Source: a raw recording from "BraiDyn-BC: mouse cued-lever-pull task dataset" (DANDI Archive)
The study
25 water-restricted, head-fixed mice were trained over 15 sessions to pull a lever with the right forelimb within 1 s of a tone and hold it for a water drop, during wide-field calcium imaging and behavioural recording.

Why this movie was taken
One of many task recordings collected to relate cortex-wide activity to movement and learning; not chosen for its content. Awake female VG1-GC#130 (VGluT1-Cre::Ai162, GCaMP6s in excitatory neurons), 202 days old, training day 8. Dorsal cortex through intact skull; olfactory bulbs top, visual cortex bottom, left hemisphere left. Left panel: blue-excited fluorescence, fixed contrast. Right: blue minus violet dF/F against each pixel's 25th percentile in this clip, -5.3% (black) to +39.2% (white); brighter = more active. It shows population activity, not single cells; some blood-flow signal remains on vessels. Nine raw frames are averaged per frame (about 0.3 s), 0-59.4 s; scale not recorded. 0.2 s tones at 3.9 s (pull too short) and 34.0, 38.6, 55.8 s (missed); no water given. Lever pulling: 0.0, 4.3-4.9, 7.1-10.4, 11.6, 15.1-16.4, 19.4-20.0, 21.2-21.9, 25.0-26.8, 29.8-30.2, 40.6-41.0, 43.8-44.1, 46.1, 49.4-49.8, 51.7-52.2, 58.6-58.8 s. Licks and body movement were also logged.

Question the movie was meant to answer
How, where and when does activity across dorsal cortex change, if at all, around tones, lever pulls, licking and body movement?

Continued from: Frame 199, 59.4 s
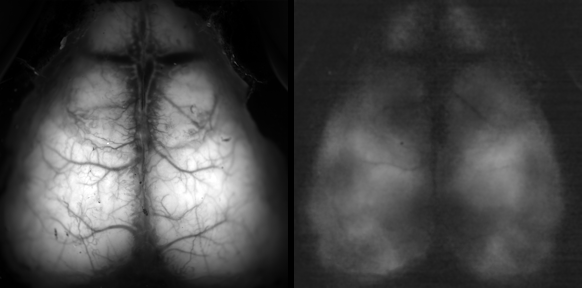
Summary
Excitatory neurons across dorsal cortex report population firing through GCaMP6s calcium signals, which blur rapid events and retain some blood-flow signal. In this mouse, cortex alternated between near silence (13.5, 23.7, 53.7 s) and activations lasting from under a second to a few seconds. Four pulls were preceded or accompanied at onset by strong bilateral frontal firing (6.9, 15.0, 49.2, 58.5 s). Usually this faded within a second while limb-related somatosensory cortex became prominent, probably through touch, proprioceptive and postural feedback (9.0, 50.1, 59.1-59.4 s); at 15.0-16.5 s lateral frontal cortex instead stayed active through a lick bout. Other pulls, including those at 19.4, 25.0, 29.8 and 43.8 s, lacked this frontal lead. Visual cortex often stayed or became active as frontal and lateral activity declined (30.6, 38.4, 42.9, 59.4 s). Similar patterns also arose without pulls: lateral frontal and somatosensory surges at 35.7-37.2 s, a midline state at 54.3 s and a cortex-wide surge at 56.7-57.0 s. Body movement, licking, arousal and spontaneous synchrony therefore probably shape activity alongside forelimb control.

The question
The movie answers this partly. Around pulls, the commonest response is bilateral central-to-lateral somatosensory activity during or after the pull (19.8, 26.4, 41.1, 50.1, 59.4 s), sometimes after a frontal burst. A left, contralateral forelimb advantage appears after some pulls (4.8, 21.0-22.2, 50.1-50.4, 52.2 s), but also without one (31.2 s), and the right is stronger at 8.7 and 41.1 s, so right-forelimb signals are not well isolated. Body movement matters most for somatosensory cortex: across thirty 2 s periods, forelimb signal follows the load sensor (rank correlation 0.73), more than frontal or retrosplenial signal does (about 0.4), with large responses at 8-10 and 26-28 s. Licking goes with lateral frontal activity, about 8 percentage points higher in frames with lick contact, but most licks overlap pulls; licks alone at 33.3-34.7 s accompany only a modest lateral response. No tone gives a clear separate response: the cortex stays flat for about 0.6 s after 3.9 s, the rise around 34.0 s began earlier during licking, and nothing strong follows 38.6 s or, up to 56.4 s, the 55.8 s tone. Brief responses could be missed.

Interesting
1. Surges at 49.2 and 56.7 s engaged nearly all dorsal cortex within one 0.3 s step, the second without a pull or lick and with below-average body movement. In another session of this mouse (day 13), comparable surges at 33.9, 34.8 and 38.7 s also came without pulls or licks; one-minute clips from three other mice of this line show no such brief, large events. They could be arousal bursts or interictal-like events, seen in some GCaMP6 lines but not in most lines tested, and this line was not tested (PMC5604087). The surges are clear, their cause is uncertain. Full-rate frames, electrocorticography, face video and non-expressing controls would test this.

2. The olfactory bulbs rose and fell with central somatosensory cortex (correlation 0.70 over the clip) and hardly at all with lateral frontal cortex (0.11): they were bright at 9.0, 21.6 and 27.6 s and stayed low during surges (49.2, 56.7, 58.5 s). Sniffing that accompanies body movement could explain this; my confidence in the pattern is moderate, in the cause low. Recording respiration while correcting blood signal would test it.

3. Visual activity repeatedly outlasted or followed movement-like activity, with varying side bias (right at 42.9 s) and also without a pull (38.4-39.6 s). It may reflect arousal, eye movement or visual input. I am moderately confident in the pattern, less so in the cause. Eye and pupil tracking, plus darkness, could separate these explanations.

